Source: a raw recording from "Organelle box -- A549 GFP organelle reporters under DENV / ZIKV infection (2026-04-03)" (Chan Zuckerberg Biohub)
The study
Live A549 human lung adenocarcinoma cells, each well carrying one GFP-tagged organelle marker, were imaged in 3D on a spinning-disk confocal in two uninfected wells, a Dengue-virus well and a Zika-virus well. The collection allows organelles and cell state to be compared across these conditions.

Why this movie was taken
It is one of 16 uninfected control fields (wells A2, B2) for this marker; this one is from well B2. Left panel: GFP-tagged NCLN, an endoplasmic reticulum marker, shown as the archive's maximum projection, which may not span the cells' whole depth; display is reduced in size, gamma 0.7, fixed contrast, and the brightest parts can saturate. Right panel: label-free phase of the same field, one plane, reconstructed from brightfield. 0.352 µm per pixel. Only 4 frames, at 0, 6, 12 and 18 h after the first frame; filming began a few hours after virus was added to the infected wells. Cells can move, divide or detach unseen between frames. Bleaching, drift and focus are not corrected. No nuclear or infection marker is shown. Fields of one well may overlap and are not independent replicates.

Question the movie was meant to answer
Without virus, what do the ER reporter's distribution and brightness, and the cells' shape, number and position, look like over 18 h, and do they change?

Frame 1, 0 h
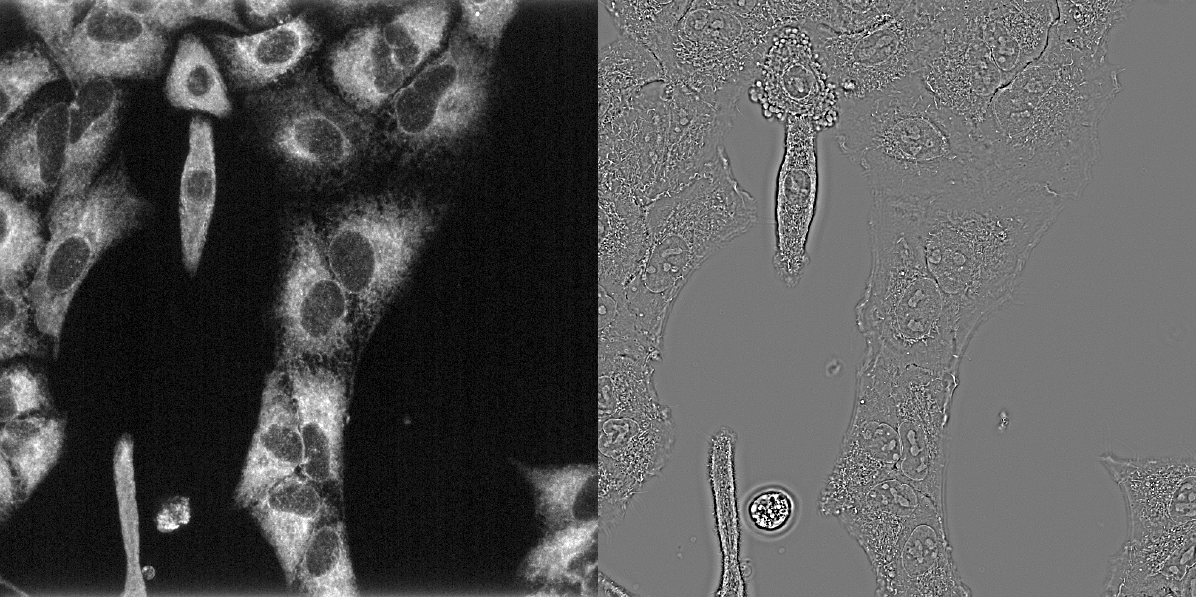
These A549 lung epithelial cells carry GFP on nicalin (NCLN), an ER membrane protein that, from other work, partners with NOMO and TMEM147 in the translocon machinery that inserts multi-spanning membrane proteins. The reporter therefore follows the ER, which is continuous with the nuclear envelope and spreads through the cytoplasm as sheets and tubules. Dengue and Zika viruses build their replication compartments from ER membrane, so this uninfected field shows how much the organelle and the cells vary on their own over 18 h.

At the start the culture is subconfluent, with epithelial sheets and strands bordering open substrate. Most cells are flat and well spread, and their ER is dense around the nucleus, traces the nuclear rim and thins into a lacy network toward the edges. The thinnest lamellae, clear in phase, carry little reporter, as expected where ER is sparse. Nuclei are dark; their faint speckle may be ER above or below them in the projection. Expression or ER content differs between neighbours.

Not every cell is spread: two are narrow and spindle-like, probably weakly attached or migrating, and one next to the upper spindle is ringed by bleb-like vesicles yet keeps an intact-looking nucleus and ER. A small round cell in the gap holds clumped, bright reporter around no clear nucleus, and is probably dying or dead. Such stressed cells occur here without virus.

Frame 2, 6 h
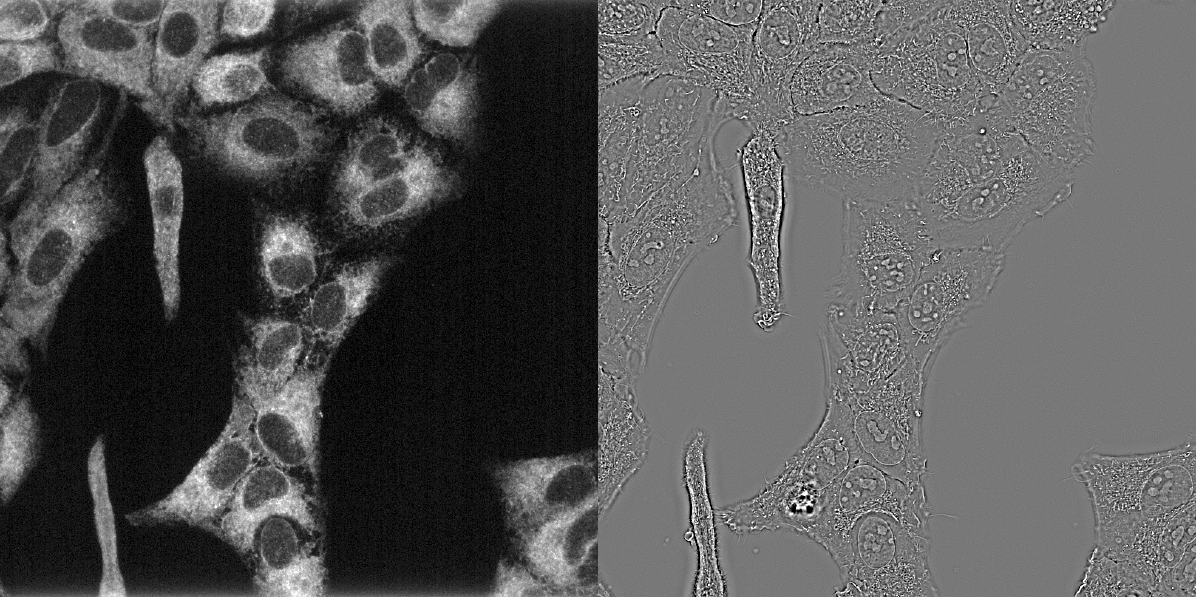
The sheet remodels over 6 h while its ER stays ordinary: NCLN still outlines the nuclei and fades toward the edges, only slightly dimmer. The central strand now holds more, smaller cells around its upper part, where two nuclei have become about five. Division, inward migration or both could explain this, since the 6 h gap hides mitosis and cell identities.

Lower in the strand, one cell extends a tapering protrusion into the gap, with ER filling its base and reaching toward the tip. This is probably actin-driven crawling, with the ER following along microtubules. The protrusion now covers the place where the small round dying cell lay, and that cell is gone; a dark granular cluster about 11 µm wide lies in or on the protruding cell, near its nucleus. The cell may have engulfed the corpse, as airway epithelial cells can (PMC7448217), but the cluster has no matching bright reporter clump, so detachment of the corpse is still possible.

The blebbed cell is no longer recognisable; it may have respread into the sheet or been lost. Both spindle cells persist. The upper one has lengthened by roughly 10 µm and advanced its tip some 17 µm into the gap, beyond the field's overall sideways shift.

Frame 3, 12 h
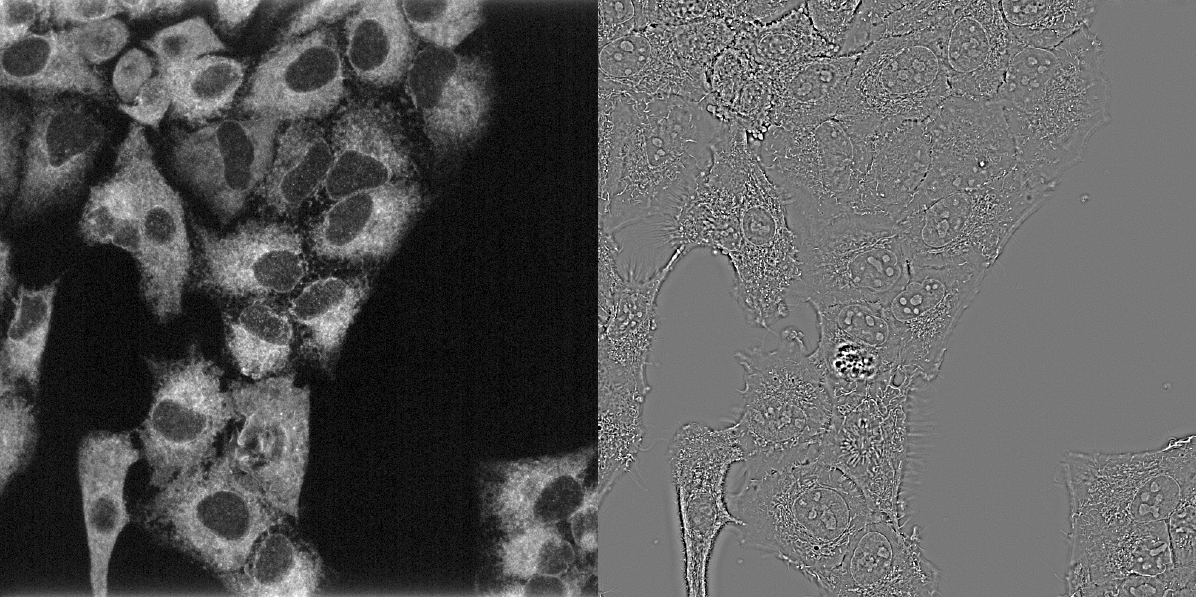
The strand and the spindle cells spread into the inner gap and close much of it, the largest change so far. The upper spindle cell has flattened into a broad cell reaching the strand's lamella; the lower one has widened from about 8 to 20 µm at its upper end, keeps a narrow tail, and touches a strand neighbour. Their form therefore looks reversible rather than a start of death, and both keep their even NCLN signal. Beside the upper one's nucleus, brighter ER surrounds rounded dark bodies, probably the lobed nucleus of a second cell pressed against it; vacuoles are less likely.

The single protrusion of 6 h is gone, replaced by a broad front. Fine fibres, probably retraction fibres, trail from the left sheet and from one strand cell's outer edge. That cell has lost its nuclear rim and nucleoli: ER strands curve around a rosette, about 14 µm wide, of radiating rods in phase. This is probably prometaphase, whose chromosomes often form such a rosette (PMC5832872), with its margin retracting as at mitotic entry (PMC9106588); nuclear damage is less likely.

In the upper sheet, two compact cells with indistinct nuclei sit among blebs where the 0 h blebbed cell had been. They could be new daughters or stressed cells.

The granular cluster now lies beside a nucleus farther up the strand, so it probably travelled with or on a cell.

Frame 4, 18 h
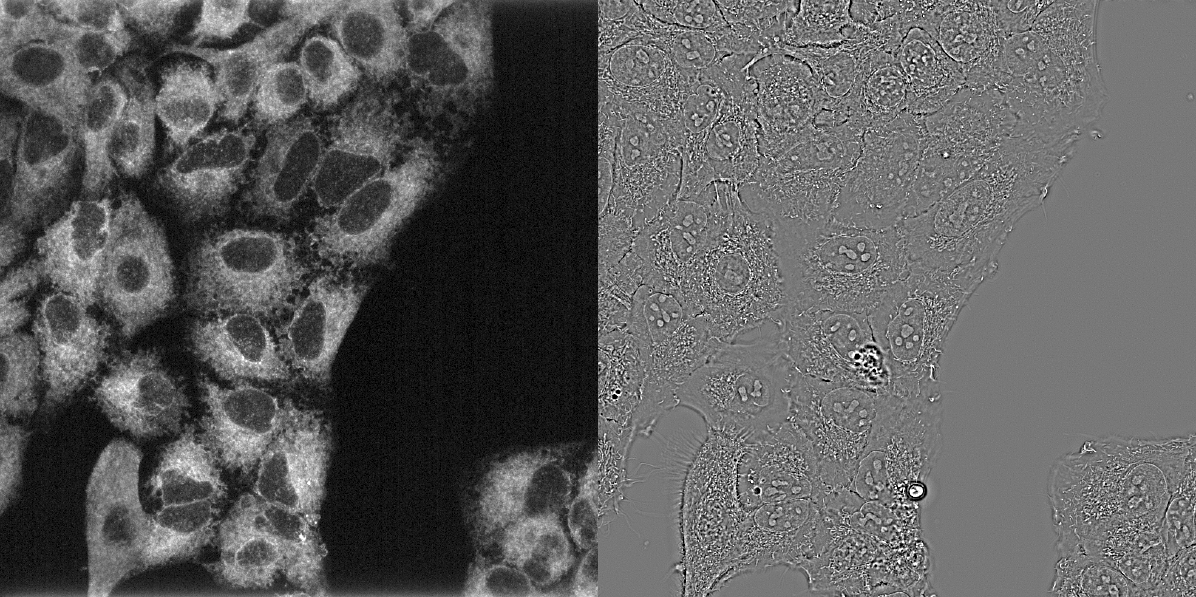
The cells are closing the inner gap and packing more tightly: the field holds roughly 38 recognisable nuclei, against about 24 at 0 h. Left sheet and strand now meet across the gap's upper part, where a cell with ER massed on one side of its nucleus spreads a thin, reporter-poor lamella. The outer border advances by no more than about 6 µm, so growth and migration probably fill space mainly between neighbours. The lower part stays open beside the former lower spindle cell, now a broad crescent with even ER and fine fibres along its edge.

The cell with the chromosome-like rosette is gone, and intact, ER-rimmed nuclei occupy its area. The lower strand now has about seven nuclei where four cells were, which favours completed division, although cells may have entered and descendants cannot be identified. Lower and nearer the gap, two nuclei face each other along a flat border, each with ER massed on its far side; they could be recent daughters, a binucleate cell or crowded neighbours.

In the upper sheet the blebs have gone, and two small cells with clear nuclei lie near the former compact pair, so those cells probably recovered or respread.

The granular cluster remains beside a nucleus, no smaller than at 6 h. At the strand's outer edge, a refractile round body and granules appear near a few bright NCLN puncta, perhaps debris or local damage. Otherwise the ER keeps its perinuclear pattern: without virus, cell arrangement changes far more than this organelle.

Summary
GFP-NCLN follows the ER of living A549 cells: dense around each nucleus, continuous with the nuclear envelope, and thinning toward lamellae that rest on adhesions and actin. At 0 h, flat epithelial cells bordered open substrate, with two narrow spindle cells, one blebbed cell and one small, round, probably dying cell in or beside the gap. By 6 h the central strand held more, smaller cells. One extended an ER-filled protrusion over the place where the round cell had lain; that cell was gone, and a dark granular cluster lay in or on the protruding cell. By 12 h the spindle cells had apparently broadened, the strand had spread across much of the inner gap, one strand cell was probably in prometaphase, and two compact cells sat among blebs in the upper sheet. By 18 h left sheet and strand had joined across the upper gap, more nuclei were packed into the field, and neither the rosette cell nor the blebs remained. Division, migration and spreading probably all contributed, but none could be tracked through the 6 h gaps. The ER remained mostly perinuclear throughout.

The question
Largely answered for this field. All four frames show uninfected cells keeping an ER that rims the nucleus and fades outward, with persistent differences between cells, including a few whose ER stays even. The brightest ER dims by about 15% over 18 h, and two other uninfected fields dim by 15 to 18%; bleaching, flattening of cells or true loss of reporter cannot be separated. Exceptions in pattern are local: clumped reporter in the round cell at 0 h, curved ER strands in the probable mitotic cell at 12 h and bright puncta at the strand's outer edge at 18 h. Shape, number and position change far more: spindle cells appear to spread (6 to 12 h), the inner gap closes mostly from 6 to 12 h and further by 18 h, cells cover about 62% of the field at first and 74% at the end, and recognisable nuclei rise from about 24 to 38. Cells may also enter or leave as the field shifts sideways, mainly in the first 12 h. One field cannot represent the well.

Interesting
1. Spindle cells appear to become broad cells between 6 and 12 h, yet their ER is even before and after, unlike the graded ER of most neighbours. This could be reversible weak adhesion in thicker cells whose ER is not yet sorted into dense centre and sparse edge. Moderately sure of the shape change; identity is inferred from position. Test: image every 10 minutes with labelled actin and paxillin, and use full z-stacks to separate thickness from ER content.

2. The granular cluster is in or on a cell at 6 h, after that cell's protrusion had covered the round cell's place, and lies beside nuclei at 12 and 18 h. It could be an engulfed corpse; it does not visibly shrink over 12 h, so any digestion is slow. Low to moderate confidence; surface debris remains possible. Test: pH-sensitive corpse dye, LAMP1 marker and z-sections.

3. The 12 h cell with curved ER strands around a rosette of rods, about 14 µm wide, still had a broad outline, with retraction fibres at its edge. It could be in prometaphase before full rounding, its ER reorganised around the chromosomes. Moderate to good confidence; nuclear damage is the alternative. Test: histone and tubulin markers with frequent imaging.

